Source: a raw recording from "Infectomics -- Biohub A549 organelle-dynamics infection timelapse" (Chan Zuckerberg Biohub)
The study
Live A549 human lung adenocarcinoma cells carrying fluorescent reporters are imaged in 3D over time on Mantis, a combined label-free and light-sheet microscope, with or without virus. For this marker the archive holds 16 Zika fields (MOI 5, well B4) and 4 uninfected fields (well A4).

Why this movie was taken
It is one field of that collection, a resource on organelle dynamics during infection; it was not chosen for what it shows. Zika virus, MOI 5, well B4. Left, fluorescence: green, G3BP1 (cytosolic; gathers in stress granules); magenta, pAL17, a viral infection reporter. From general knowledge, not the record, such sensors are anchored in the endoplasmic reticulum and enter the nucleus once cut by the viral protease. Right, label-free phase of the same field, one plane. 67 frames, 30 min apart, 3 to 36 h after infection (taking the archive's time as the first frame); 0.227 µm per pixel. Fluorescence is a projection that may not span the cells' depth, at gamma 0.7 with fixed contrast; bright parts can saturate. Bleaching, drift and focus are uncorrected. Fields of one well may overlap.

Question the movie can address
Do the distributions of G3BP1 and the reporter, and the cells' appearance, change over the recording, and if so when and in which cells?

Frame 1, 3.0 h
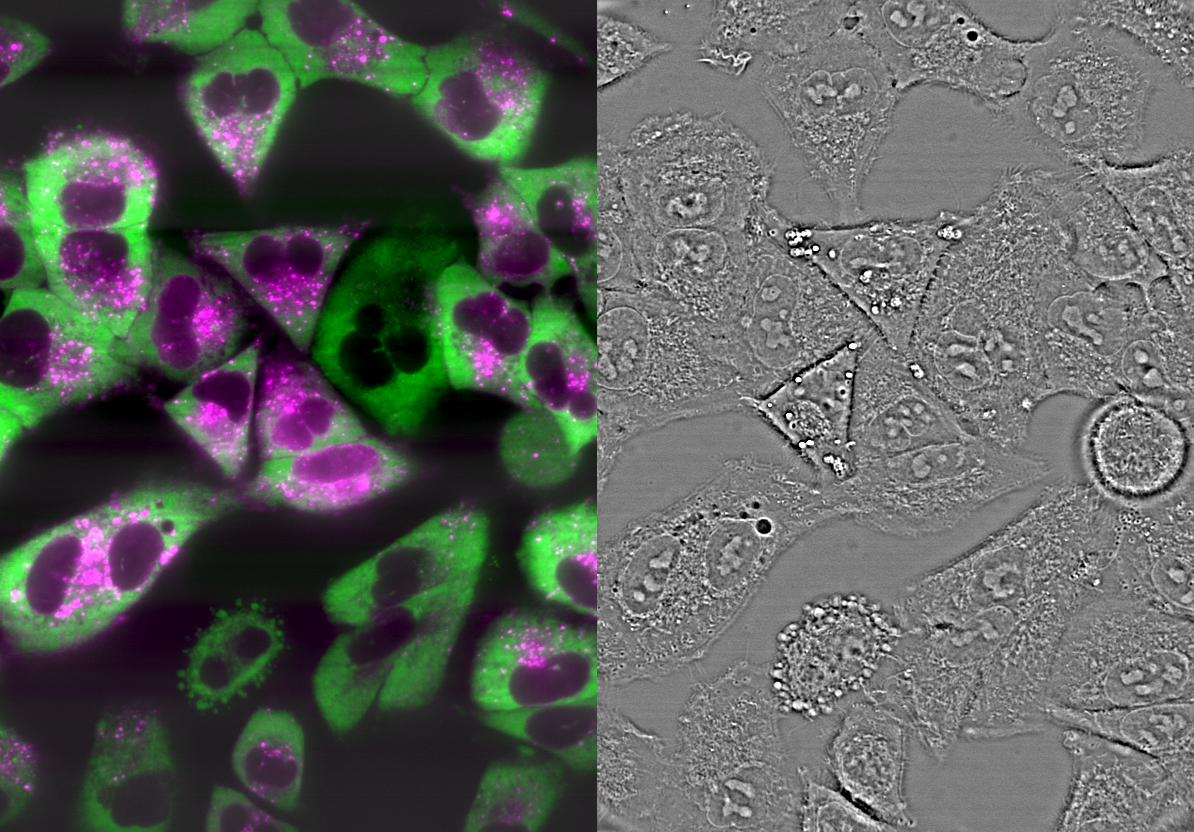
These A549 lung epithelial cells carry two sensors of the contest between virus and host. G3BP1 is an RNA-binding protein that normally stays dispersed in the cytosol; when translation stalls, it condenses with untranslated mRNA into stress granules. Zika translates its polyprotein at the ER, where the viral protease NS2B-3 matures it. If pAL17 works like similar sensors, that protease should free its fluorescent part to enter the nucleus. The recording can therefore probe when viral protease becomes active in each cell, and whether G3BP1 condenses.

At 3 h the cells look largely unstressed: G3BP1 fills the cytoplasm smoothly, spares the nuclei and forms no evident granules. Reporter sits mostly in clustered juxtanuclear puncta rather than an ER-like network, probably endolysosomal or aggregated protein. Nuclear reporter is weak in most cells but clearer in a few central ones. This early it may be baseline leakage or out-of-focus signal rather than cleavage, so later change matters more than presence. Expression varies, and one large cell with a multilobed nucleus or several nuclei has almost no reporter, so it may be unable to report infection.

Most cells are spread, with distinct nucleoli. One is rounded, with G3BP1 throughout and no visible nucleus, possibly in mitosis; another is shrunken and fringed with G3BP1-containing blebs, probably dying, too early to blame confidently on Zika.

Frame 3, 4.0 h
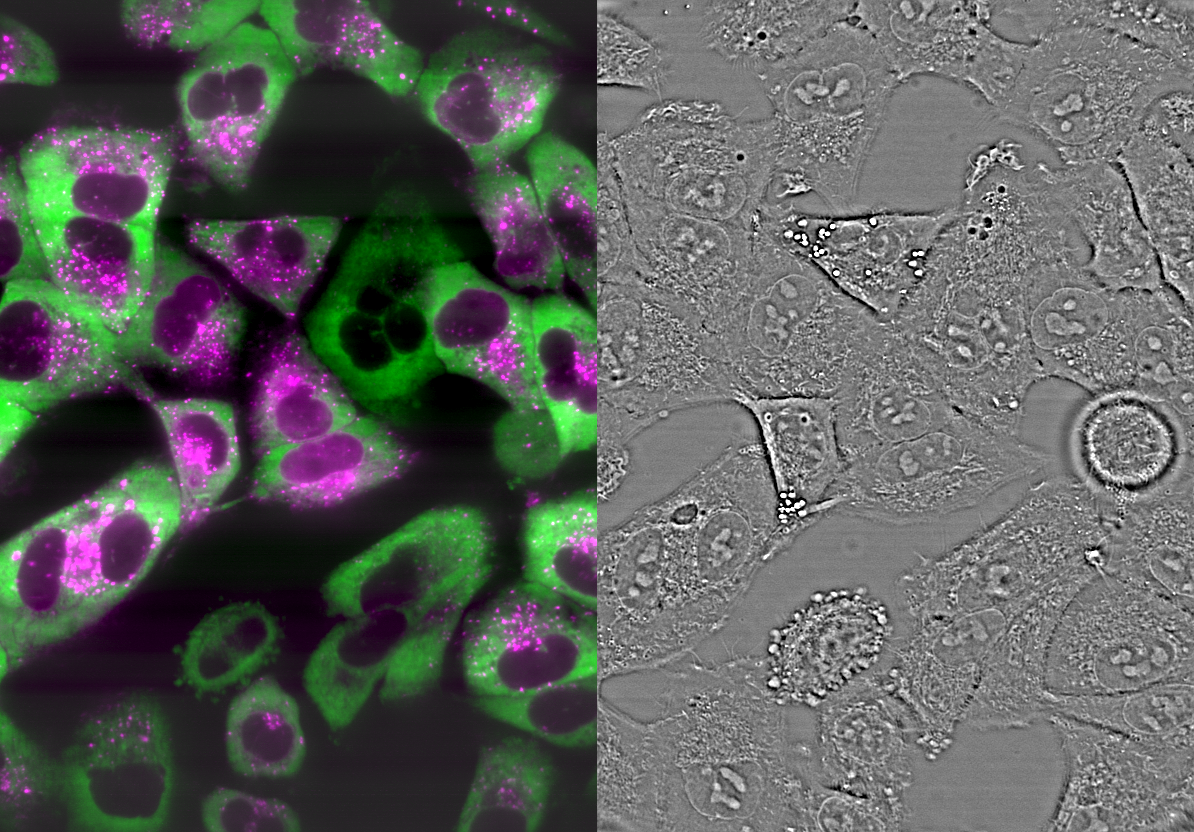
The cells spent this hour moving and remodelling their edges, with no clear sign yet of a response to Zika. G3BP1 stays smooth in the cytosol, so no stress-granule response is evident. Reporter puncta shift and regroup beside the nuclei without a field-wide rise in nuclear signal. The small triangular cell pulls away from its neighbour and becomes compact, trailing a thin process. Its nucleus looks brighter, but puncta now overlie it, so this is weak evidence of cleavage.

The multinucleate cell pushes out a thin sheet with a ruffled margin, and round vacuoles appear behind it. In the large binucleate cell, similar vacuoles exclude G3BP1, then disappear or change by 4 h. These are probably macropinosomes, expected in KRAS-mutant A549 cells and not specific to infection.

The round cell has not divided, leaving slow mitosis, arrest or poor attachment possible. The blebbed cell keeps its G3BP1 and nuclear outlines, so its membrane has probably not ruptured; "probably dying" was too firm.

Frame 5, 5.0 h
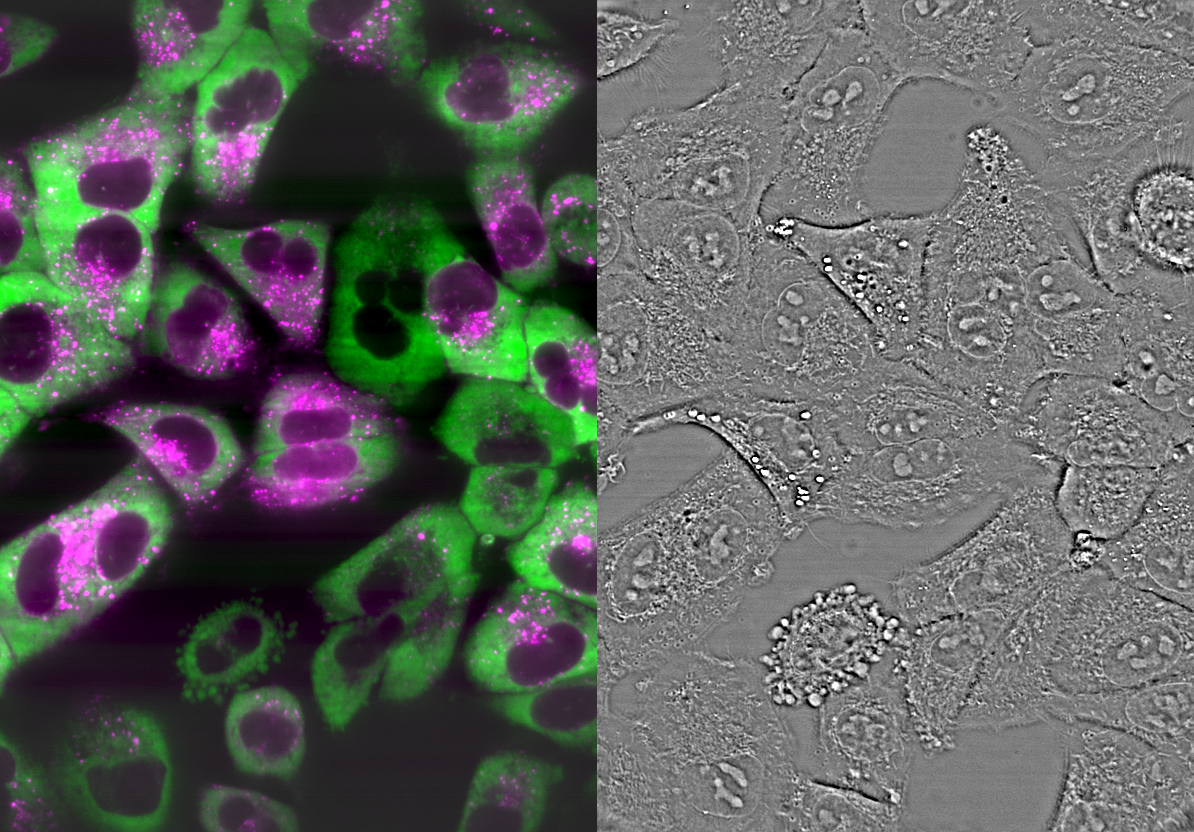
The round cell completes division, so its earlier rounding was mitosis, not arrest or poor attachment. By 4.5 h it has split into one spreading daughter and one still-round daughter. By 5 h both are flattened against each other, and G3BP1-poor nuclear areas have reappeared, which fits nuclear envelopes resealing and excluding the cytosolic protein. At this stage Zika exposure has not stopped this cell from cycling, though whether it is infected is unknown.

A cell at the field's edge bulges and then rounds up, leaving fine fibres attached to the substrate, probably entering mitosis in turn. The small triangular cell spreads again, and its nucleus is no longer bright once the puncta move aside, weakening the earlier hint of cleavage. The central pair of nuclei keeps the clearest reporter signal without a convincing rise.

G3BP1 still forms no evident stress granules. The multinucleate cell's protrusion narrows, and the blebbed cell persists with longer blebs but retained G3BP1.

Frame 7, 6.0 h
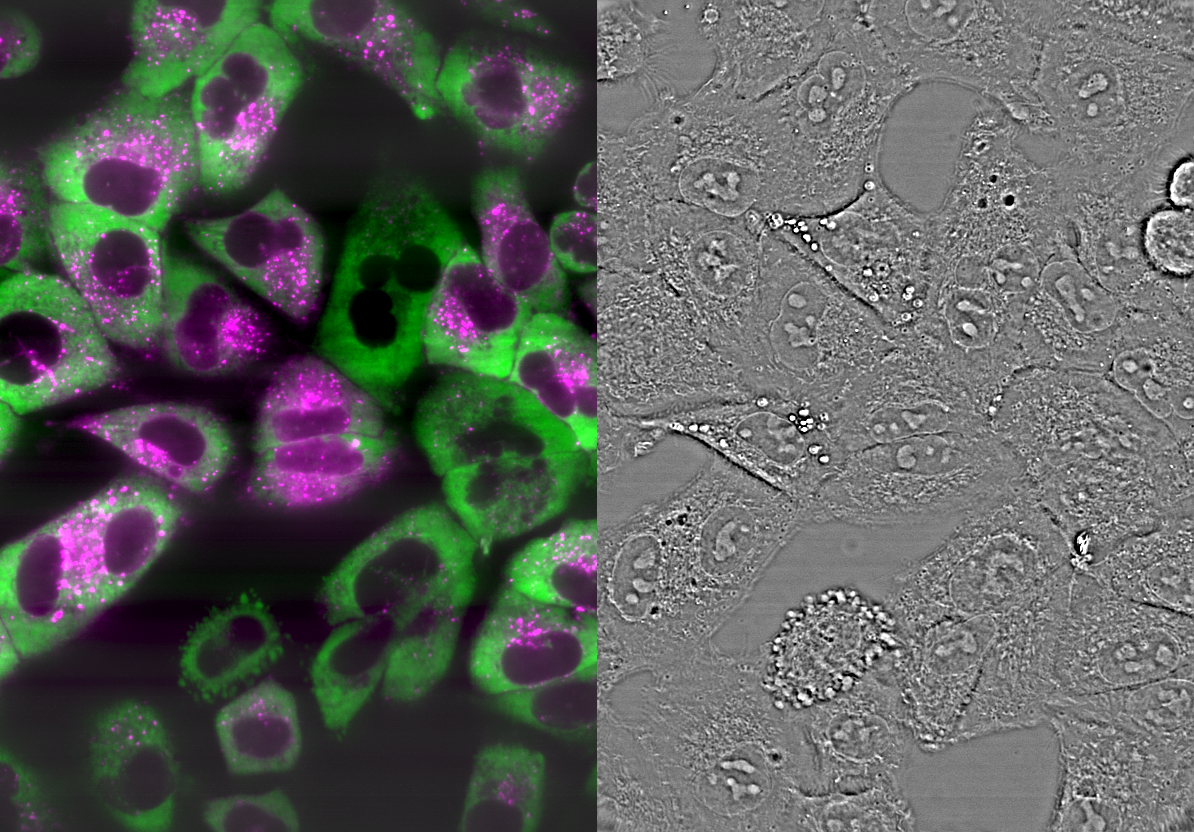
The rounded edge cell completes mitosis, confirming the earlier guess: it has become two round daughters by 5.5 h, within about an hour of rounding up, and both are still round at 6 h. The earlier daughters keep flattening, and their G3BP1 becomes fainter and mottled, most simply because the same cytosol is now spread into a thinner layer. Two divisions show that Zika exposure has not stopped cycling across this field, though neither cell is known to be infected.

The multinucleate cell's narrow protrusion curls into a ruffled tip at 5.5 h, then withdraws. Another cell now extends a thin, G3BP1-containing process into that gap. Such protrusion and retraction is ordinary motility.

G3BP1 shows no convincing stress granules, and the central pair's nuclear reporter stays highest without a clear rise. A thin boundary separates that pair, so they are probably two cells, each with its own reporter level. The blebbed cell persists and still holds its G3BP1.

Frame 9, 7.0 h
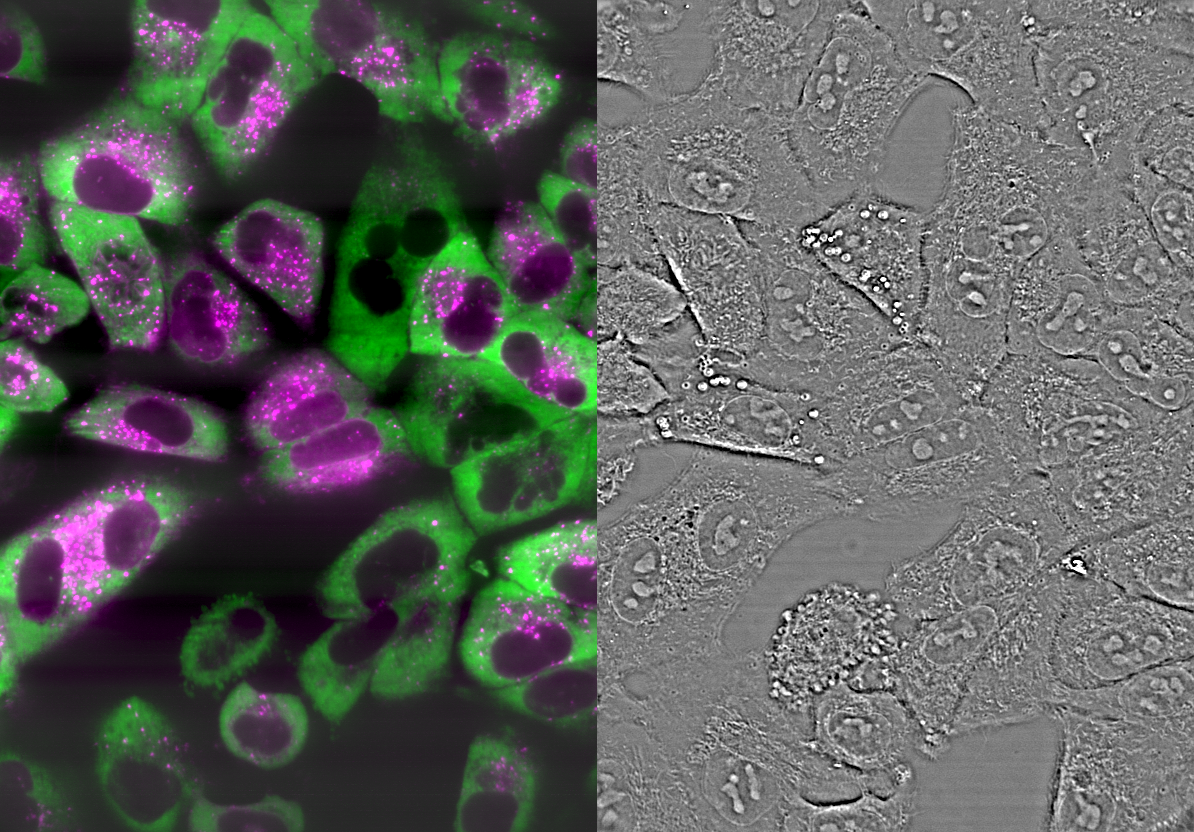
Another cell divides and its neighbour starts to follow, so the cell cycle is still running at 7 h. In the cell at the field's edge, the nuclear outline is lost by 6.5 h, G3BP1 seeps into the former nuclear area and reporter puncta scatter; by 7 h two compact daughters lie there. The adjacent cell has a sharp nucleus at 6.5 h, but by 7 h only a ragged G3BP1-poor area remains, probably chromosomes excluding cytosol after nuclear envelope breakdown. In both cells, puncta lined up across the nucleus in the frame before its outline was lost, perhaps gathered in a prophase nuclear groove. Mitosis therefore mixes nuclear and cytosolic reporter, which would reset this readout in dividing cells.

The round daughters from 6 h have flattened and their nuclei exclude G3BP1 again. The triangular cell's corners retract and it becomes compact. G3BP1 forms no clear stress granules, and nuclear reporter shows no convincing field-wide rise.

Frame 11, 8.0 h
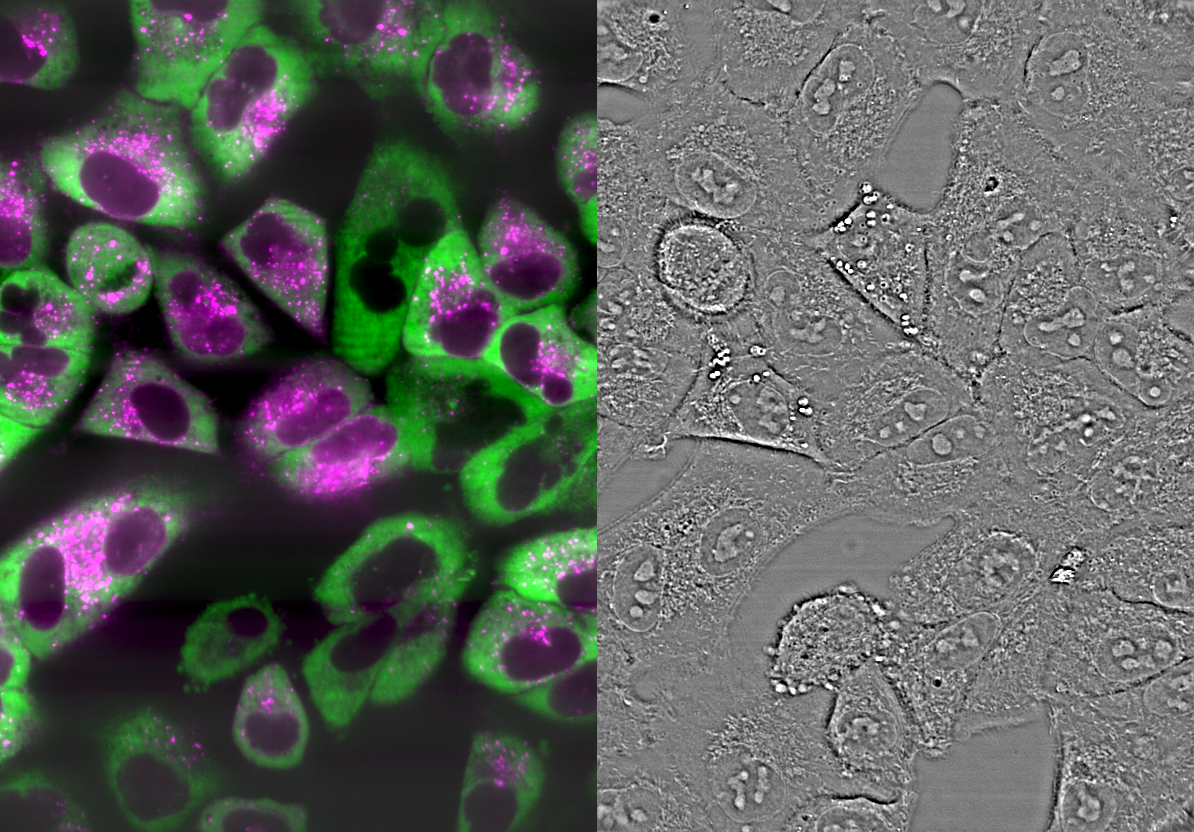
The neighbour that had lost its nuclear outline completes its entry into mitosis: by 7.5 h it is round, and a dark bar crosses it, most likely the metaphase plate, where packed chromosomes exclude G3BP1. The bar is still unsplit at 8 h. Half an hour or more at metaphase is compatible with normal chromosome alignment and checkpoint release, so this is not evidence of a virus-induced arrest. Its reporter puncta stay scattered around the plate, and its G3BP1 stays diffuse. The cell below widens toward the space it vacated.

The two compact daughters at the field's edge flatten against each other by 7.5 h, and their nuclei exclude G3BP1 again. The upper daughter's G3BP1-poor area is lobed at 8 h, perhaps an irregular re-forming nucleus.

The blebbed cell loses most of its fringe between 7.5 and 8 h yet keeps its G3BP1, so its blebbing is at least partly reversible and is still not rupture. Elsewhere there are no clear stress granules and no convincing rise in nuclear reporter.

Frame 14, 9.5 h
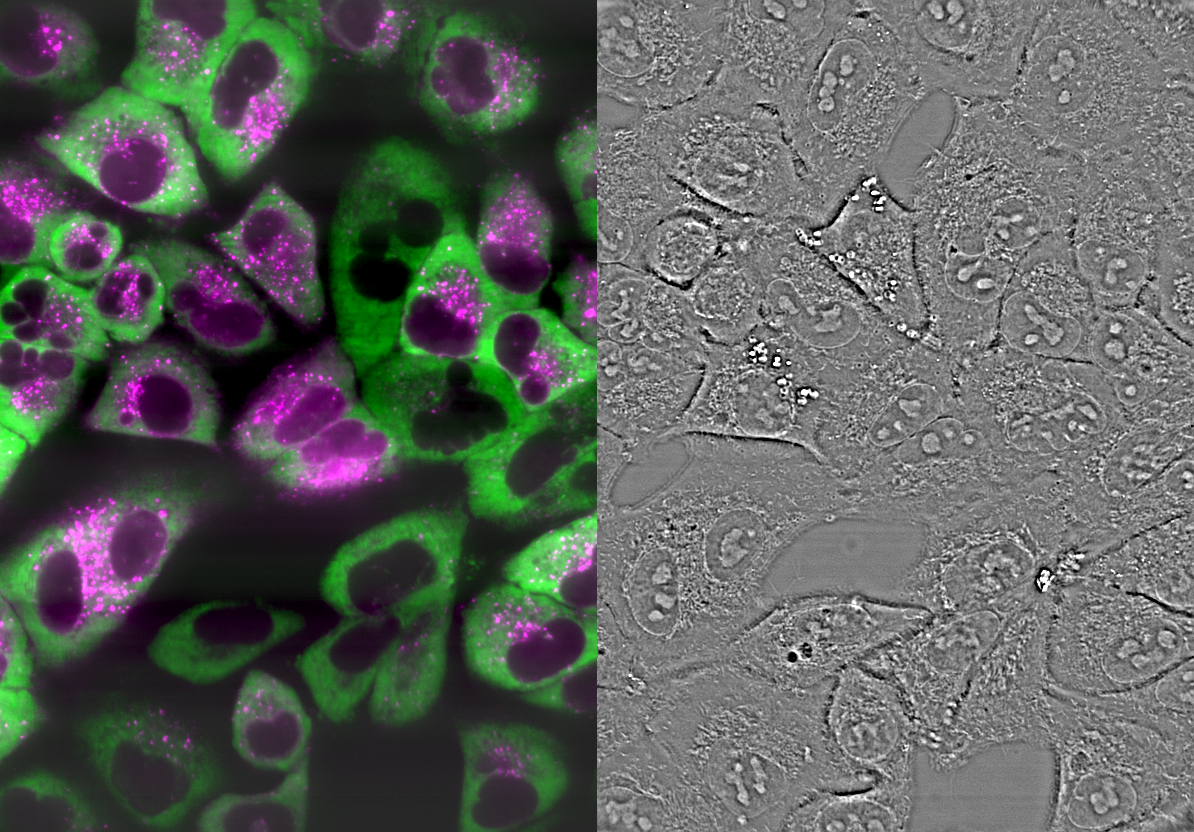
The metaphase cell passes its checkpoint and divides, so its long wait was not an arrest. Its plate persists at 8.5 h, at least an hour after first appearing, and by 9 h two round, blebbing daughters lie side by side, with reporter puncta gathered where they meet. By 9.5 h G3BP1 is excluded from their re-forming nuclei, although these areas look irregular.

The earlier daughters at the field's edge now both show several rounded G3BP1-poor lobes. Lobed nuclei or micronuclei from imperfect segregation are plausible, but some lobes could be vacuoles. A549 cells are aneuploid, so Zika need not be involved.

The formerly blebbed cell loses its remaining blebs and spreads into a smooth spindle by 8.5 h, keeping its G3BP1 and a clear nucleus. This corrects the first note's "probably dying": it has recovered, perhaps by re-establishing adhesion.

G3BP1 still forms no clear stress granules, and nuclear reporter in the central pair does not rise.

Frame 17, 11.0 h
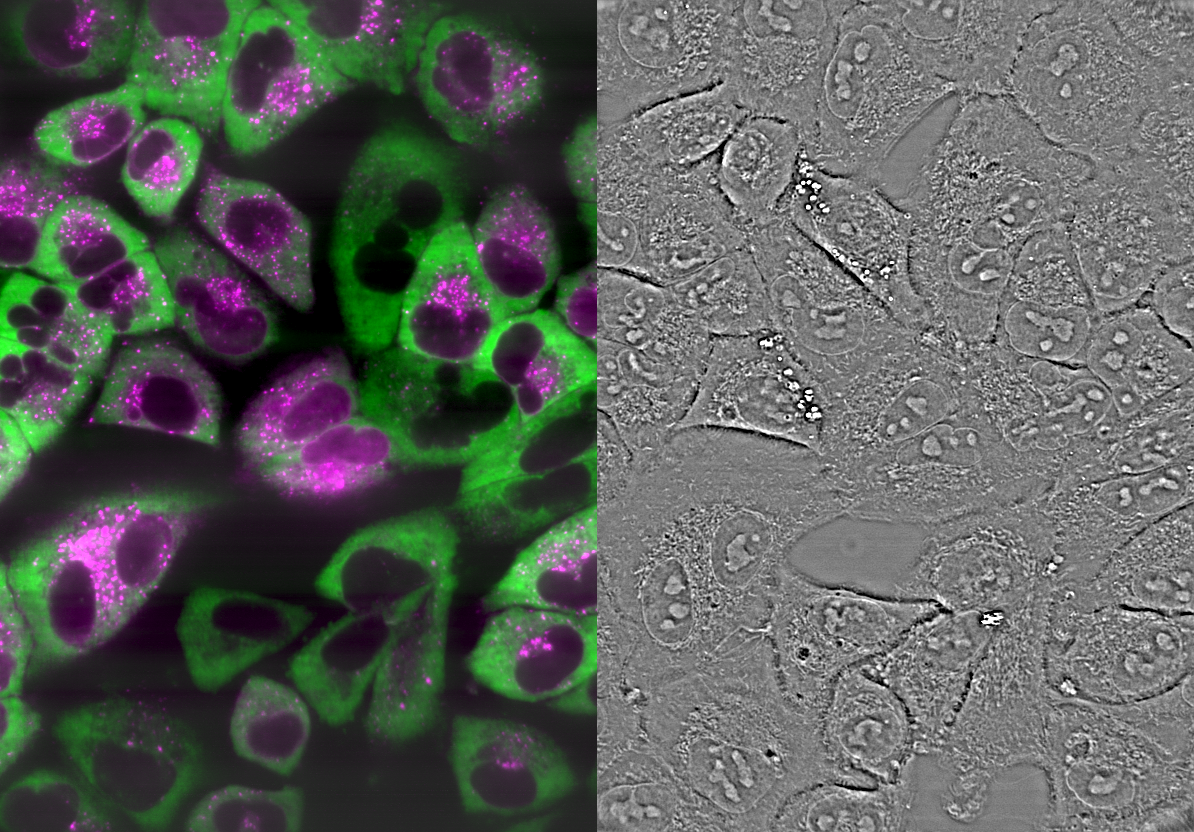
Another cell passes through mitosis, and faster than the one that waited at metaphase. The broad cell near the upper left still has an intact, G3BP1-excluding nucleus at 9.5 h. By 10 h its envelope has broken down, with G3BP1 entering around a ragged dark area, probably chromosomes, and reporter puncta pushed toward the periphery. By 10.5 h two blebbing daughters are joined by a narrow bridge, and by 11 h both are flattening, with G3BP1-free nuclei and puncta regrouped beside them. Faint reporter outlines the new nuclei, consistent with some of it residing in the ER and nuclear envelope. Cycling therefore continues at 11 h, though this cell's infection status is unknown.

The pair born at 9 h spreads into tightly apposed cells with irregular nuclei. The edge daughters' lobes persist, making abnormal nuclei more likely than transient macropinosomes, though not proven.

G3BP1 still forms no clear stress granules, and nuclear reporter shows no sustained rise, so neither reporter yet reveals a response to Zika.

